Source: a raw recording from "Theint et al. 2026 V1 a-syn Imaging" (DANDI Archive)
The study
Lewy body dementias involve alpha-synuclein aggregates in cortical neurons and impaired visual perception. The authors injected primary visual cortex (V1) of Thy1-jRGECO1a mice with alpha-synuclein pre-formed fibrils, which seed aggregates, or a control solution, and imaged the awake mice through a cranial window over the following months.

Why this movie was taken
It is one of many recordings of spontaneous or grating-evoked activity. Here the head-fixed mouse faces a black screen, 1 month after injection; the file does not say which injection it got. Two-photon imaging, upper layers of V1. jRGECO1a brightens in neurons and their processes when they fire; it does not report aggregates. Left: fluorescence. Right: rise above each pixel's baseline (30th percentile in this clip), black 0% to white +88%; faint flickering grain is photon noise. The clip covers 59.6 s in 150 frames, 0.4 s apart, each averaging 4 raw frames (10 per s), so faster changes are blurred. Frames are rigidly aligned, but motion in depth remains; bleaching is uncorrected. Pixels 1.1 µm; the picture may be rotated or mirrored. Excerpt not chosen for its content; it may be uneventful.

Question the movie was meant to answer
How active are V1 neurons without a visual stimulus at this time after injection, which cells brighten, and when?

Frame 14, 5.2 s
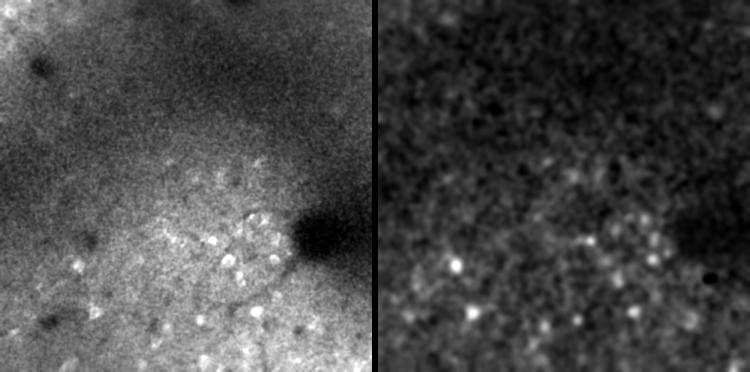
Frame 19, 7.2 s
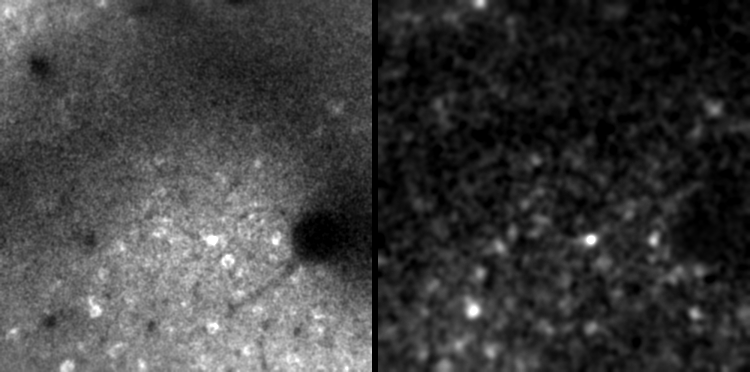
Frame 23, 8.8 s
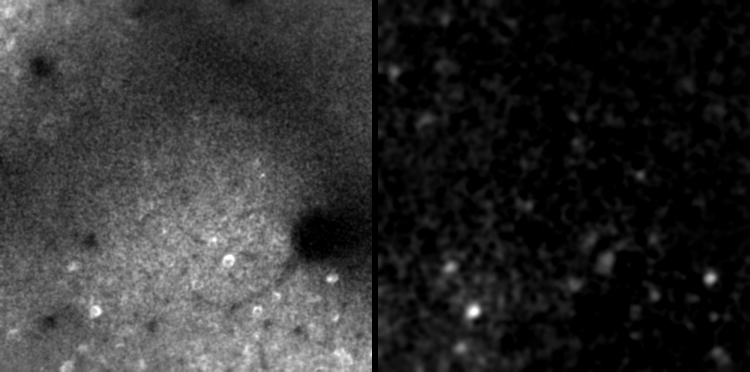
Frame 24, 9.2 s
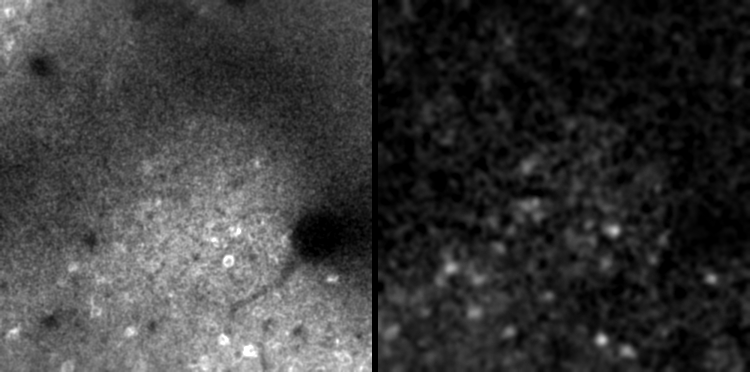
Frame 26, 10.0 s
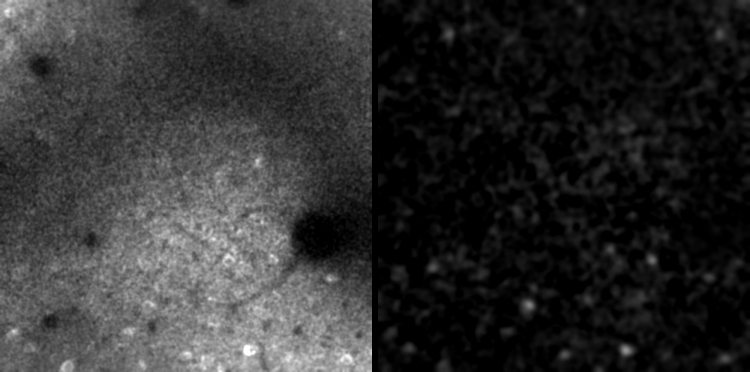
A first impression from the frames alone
The two largest population events seem to run through the same cells in a similar order, faster the second time. Seen: one outer-cluster soma is up first (4.0-4.8 s; 49.2-49.6 s). The strong cluster soma with the sideways taper and the near-corner soma follow (5.2-8.4 s; 50.0-51.2 s). A soma just below the large vessel switches on as the neuropil falls (8.4-8.8 s; 51.2 s). A filled near-edge soma is strong with a rebound swell (9.2-10.0 s; 52.4-52.8 s). The notes report shared membership but not shared order. Inference: a stereotyped sequence, taking about 5-6 s the first time and 3-4 s the second. Against it: the near-edge soma also looks bright at 6.8 s, a soma beyond the cluster is early in the first event but late in the second, there are only two events, and both share a displaced plane in the middle. The first cell and the last step lie mostly outside the strongest displacement, so depth alone does not easily explain the order.

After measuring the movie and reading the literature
Two bursts share cells, weakly share their order
In one minute from one resting mouse, the two biggest bursts of visual-cortex activity shared 54 of 177 cells in a loosely similar order, but the first burst went back and forth between two patterns and the tissue was displaced in both, so this is not good evidence for one replayed sequence running faster.

Two tests that the replay claim needs could not be run: onsets in the unaveraged 10 per s data, and an independent depth or behaviour record. A third went against it. Matching each frame of event 1 to the three phases of event 2 gives the path 1-2-1-2-3, not a stretched 1-2-3. Twelve of 13 frames are clearly labelled, the two halves of the field agree on them, and the path survives removal of the five named cells. The two passes inside event 1 do not share an order (rho -0.26, n=34). This is one pair of events and no path-level surrogate was run. Event 2 is shorter, on this reading, because it alternates less.

What is seen: all five named cells come up when the first reader says. They are weak evidence by themselves, because the leader fires about 14 times in the minute, and the soma below the vessel dims whenever population activity rises, also outside the two events. Its late onset may be return from a dip.

Membership is clearly shared: 54 of 177 cells are active in both events where 36 are expected. Order is shared more weakly. Onset rank correlation is 0.34 and centre of mass 0.46, above shuffle; peak order is 0.11 and not significant. In favour of order, onsets in the opening phase correlate at 0.58 in 23 cells, and each half of event 1 resembles event 2 (0.33 and 0.41). Against it, values move with the window and are not exceptional beside other windows, and 1 of 6 event pairs in this movie is above shuffle. In five other movies 4 of 25 pairs are, none consistently.

Displacement matters more than the reader allowed. Dark structure away from cells changes alike in both events (0.32; quiet 95th percentile 0.10, ordinary off-baseline values 0.12-0.20), and it labels the three phase-2 frames as phase 2. The effect is small, weakens with strict masks, and could include neuropil leakage. Onset order survives removal of the worst frame (0.37). Displacement is a contributor; whether it is the main cause is untested.

The likeliest account, inferred, is two movement or arousal bouts recruiting cells with stable individual kinetics. The nearest paper opened, on filmed fidgets in mouse visual cortex (PMC9512619), already describes that, and persistent spontaneous V1 sequences are in PMC8376248. Only the alternating path is left as new, from one event. The source paper could not be opened; its record says nothing about event order. Injection type is unknown, so nothing here bears on synuclein.

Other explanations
(1) Plane displacement produces most of the order: about 22% as main cause. For: cell-excluded dark structure also labels 3 of 3 state-2 frames (6.0, 8.4, 8.8 s; half-block support 1.0, 0.90, 0.98) and 7.2 s as state 1 (0.98); 6.0 s is the worst-displaced frame (match 0.64 vs 0.72, 2 px local shift). Against: most other frames are weakly labelled; the effect weakens with stricter masks and with hand-picked vessel boxes, where several labels are lost; neuropil may leak into dark pixels; the state-2-minus-1 change repeats more in cells (0.48) than in dark structure (0.12); onset order survives dropping 6.0 s (rho 0.37, p 0.003). Not testable: absolute depth.
(2) A genuine circuit-generated sequence, compressed in event 2: about 10%. For: onset order above shuffle, both halves of event 1 resemble event 2 (0.33, 0.41), opening-phase onsets 0.58. Against: event 1 re-enters earlier states, its two halves do not share order, peak order is not shared, the 27 s event is not significantly ordered like either large event (0.20, p 0.18; 0.14, p 0.21). The lag-resolved test on 10 per s data could not be run.
(3) Chance plus picking five cells by eye: about 3% for the whole pattern, but it can account for A leading, since A fires about 14 times a minute.

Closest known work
Nearest: PMC9512619 (opened). Two-photon imaging of mouse visual cortex around spontaneous fidgets; global events in which neurons are active, phasic, depressed or neutral, stable across trials for each neuron. Same: repeated events with cell-specific time courses including suppressed cells. Differs: filmed behaviour, many trials, no added translational motion; here two bouts, no behaviour record, visible displacement. Left as new: only the alternating path of population states in the longer bout, seen in 1 event.
PMC8376248 (opened): spontaneous V1 layer 2/3 ensembles keep members for weeks, with positive and negative locomotion correlations and sequences (seqNMF) that persist across days. Same: repeated membership and sequences. Differs: GCaMP6, longer sessions, no time-compression claim in the passages read.
PMC11015011 (opened): neurons specifically inactivated during ensembles, more so when running. Same: cells like D. Differs: visually evoked.
PMC9905016 (opened): stereotyped low-dimensional V1 activity follows small body movements. Differs: sound-evoked, electrophysiology.
PMC7318612 (search summary only): axial motion during behaviour contaminates multiphoton traces.

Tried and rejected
D's late onset as simply the plane coming back: not established. D does not follow the dark-structure index (r 0.05) and stays opposed to population activity in quiet periods (r -0.51); but that index is field-wide, not local to D. Bulk lateral drift: tile shifts mostly 0-1 px except at 6.0 s. Saturation: 0.05% of pixels. Spatial sweep: order hardly correlates with x or y; partialling position leaves 0.39. Contrarian cells driving the order: excluding them leaves centre of mass 0.44, but onset falls to 0.24 (p 0.11) in the widest window. Neuropil timing: partialling it leaves 0.37. Not run: a surrogate test of the state path, unaveraged 10 per s onsets, and matching of cells to this mouse's other sessions. One script failed on a library argument and was rewritten.
Could processing have made it? Averaging 4 raw frames limits lags to 0.4 s and mixes motion with signal inside a frame. Rigid alignment leaves motion in depth. The clip is 60 of 300 s, so there are only two large events to compare. Traces came from the left panel with the stated gamma undone, not from the dF/F display, so display clipping is not the cause.

